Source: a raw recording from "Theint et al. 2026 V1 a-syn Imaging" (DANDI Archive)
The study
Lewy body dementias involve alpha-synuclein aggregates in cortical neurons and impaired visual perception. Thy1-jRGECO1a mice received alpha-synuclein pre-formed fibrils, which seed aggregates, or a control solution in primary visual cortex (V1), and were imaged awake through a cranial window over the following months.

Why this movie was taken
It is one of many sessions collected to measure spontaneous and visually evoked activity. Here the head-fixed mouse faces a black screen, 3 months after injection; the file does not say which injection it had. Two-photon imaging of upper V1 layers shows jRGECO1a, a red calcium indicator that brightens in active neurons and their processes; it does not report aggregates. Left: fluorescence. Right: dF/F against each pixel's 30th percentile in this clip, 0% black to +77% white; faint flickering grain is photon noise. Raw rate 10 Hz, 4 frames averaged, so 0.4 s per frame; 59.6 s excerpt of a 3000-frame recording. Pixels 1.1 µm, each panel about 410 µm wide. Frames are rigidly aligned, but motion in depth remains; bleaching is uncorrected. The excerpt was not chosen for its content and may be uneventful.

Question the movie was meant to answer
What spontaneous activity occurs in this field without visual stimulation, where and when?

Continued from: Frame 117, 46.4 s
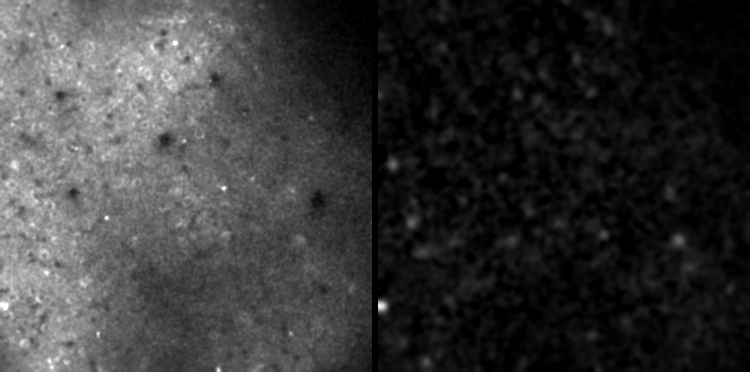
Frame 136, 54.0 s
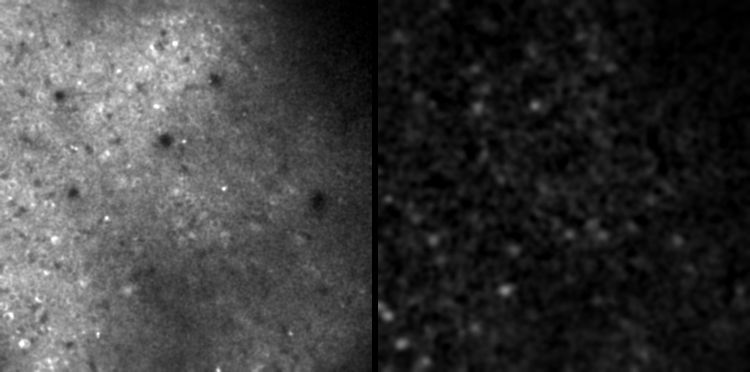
Firing rises once more, falls to near-silence, recovers in a few separate neurons, and ends with a modest many-cell rise. Neuropil rebounds at 46.8 s with few strong somata, then drops steeply by 47.2 s while the constant specks hold. The saturated left-edge cell declines in steps over 46.4–47.2 s and is almost lost by 47.6 s, a graded course that fits waning firing and calcium clearance.

From 48.8 s, a ring-like upper-field cell and one right of centre brighten weakly while neuropil stays dark, suggesting cell-specific drive. The right-of-centre cell is still lit at 50.4 s, when two cells left of centre join and the lower-edge soma nears the display limit; all four are weak or lost by 51.6 s. The leftmost of the left-of-centre pair brightens again at 52.8 s, probably a second burst.

The strongest firing here comes at 53.2 s, when a lower-left neuron and one right of centre brighten sharply within one frame against modest neuropil. The first is weak 0.4 s later and the second by 54.0 s, so both probably fired short bursts. Neuropil peaks at 53.6 s and is still modestly raised at 54.0 s, with scattered somata. Focus is steady, so weak shared input is likely. A cell near the lower-left corner stays lit from 52.8 to 54.0 s, so it probably fires for longer.

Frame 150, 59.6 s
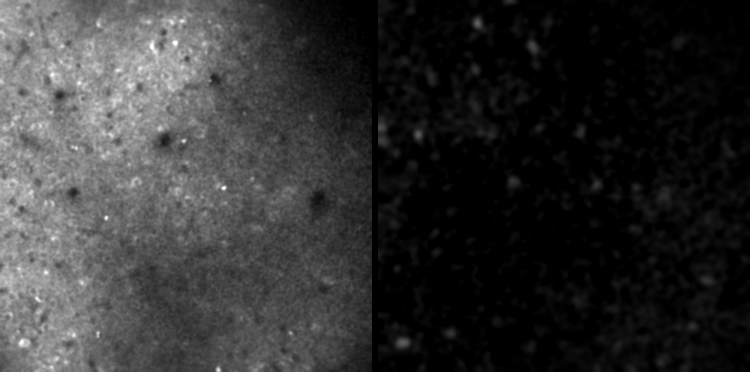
Firing passes between neurons in separate, mostly short bursts, and the excerpt ends nearly quiet. A cell below and left of centre persists, fading, from 54.0 to 56.0 s and is gone by 56.8 s. At left, a soma absent at 56.0 s rises at 56.4 s, stays near the display limit at 56.8–57.6 s and outshines its surroundings in raw fluorescence, making it the clearest firing here. Two lower-left cells nearby are bright by 57.6 s; one was already rising at 56.8 s. All fall in steps after 57.6 s and are lost by 58.8 s. The cell left of the central vessel lights at 54.8 s, disappears, and returns at 58.8 s, as it did earlier, so it probably bursts recurrently.

Lower-right somata and neuropil brighten at 56.0 s while left neuropil darkens. The constant specks are unchanged, so activity is probably uneven across the field rather than the tissue tilting. At 58.8 s almost everything dims and the specks dim slightly too, so a small depth shift may add to the quiet, but they are normal at 59.2–59.6 s and the field is still nearly silent. The cell near the lower-left corner credited at 54.0 s declines in steps to nothing at 54.8 s, returns at 57.6 s and again at 59.6 s, so it too probably fires in separate bursts.

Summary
In V1, recurrent and thalamic input, shaped by arousal, can drive neurons without patterned vision. Spiking admits calcium, and jRGECO1a reports it with a short lag; in other Thy1-jRGECO1a mice, V1 signals halve in roughly 0.1–0.2 s [PMC6181368]. Over this minute, small and changing sets of neurons fired against mostly dim neuropil. One central cell was near the display limit by 0.4–0.8 s and faded by 2.8 s. An upper-left cell fired repeatedly between 4.8 and 13.6 s and again at 39.2 s. The neuron touching the central vessel brightened from 30.8 s, stayed strong at 31.6–32.0 s and decayed by 33.6 s. A ring-like lower-left cell faded gradually from 42.0 to 43.2 s, and a left-side soma stayed near the limit at 56.8–57.6 s. Many-cell rises came near 4.4, 12.8, 22.0, 24.8, 29.6, 33.6, 39.2, 41.6, 46.0 and 53.6 s, probably from weak shared input. Field-wide lulls came at 10.0, 21.2, 36.8 and 44.0 s. In these lulls neuropil fell 8–13% below its typical level while calcium-insensitive specks stayed bright, so they fit a real drop in population activity better than depth motion. The field ended nearly quiet.

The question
The movie answers it largely. Spontaneous activity is present throughout, mostly as sparse bursts lasting a few seconds or less in scattered somata, with many cells active repeatedly. About 80% of the strongly active cells lie in the left half; the dim right side and corner may hide others. Typically no more than a few cells are strong at once, and about eleven at most. Superimposed on this, neuropil rises and falls together across some 400 µm, changing within 0.4–1 s. In other mice, V1 neuropil is likewise far more coherent than individual cells [PMC5519560]. So the population is weakly synchronized at the level of neuropil, while strong bursts remain largely cell-specific. Depth motion is clear only near 2.0–2.4, 38.4–38.8, 40.8 and 42.4 s. What drives the shared swings was not recorded, and one clip with unknown injection cannot show any alpha-synuclein effect.

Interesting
1. Some cells fire long or recurrently: the lower-edge soma from 0.4 to 4.4 s and again near 38.4, 41.6, 44.8 and 50.4 s, and the upper-left cell. This could be ordinary unequal firing rates or hyperexcitability. I am fairly sure of the recurrence, not its cause. Tracking the same cells through all 3000 frames, with known injections, would test it.

2. Upper-edge neighbours light together at 32.0 and 41.6 s, though the pairs seem to share only one member. Both times fall within field-wide rises, so common input is plausible without any special local link. Confidence is low; shuffled pairwise correlations over the whole recording would help.

3. The network repeatedly drops into lulls of under a second and rebounds, as at 36.8 and 21.2 s. Fluctuations in arousal or locomotion are one candidate, but in darkness only about 28% of V1 excitatory neurons respond to running, against 47% during visual stimulation [PMC5030095]. Intrinsic cortical up-and-down dynamics are another. I am fairly sure the swings are neural, unsure of the driver. Pupil and running records, or simultaneous field potentials, could separate these.

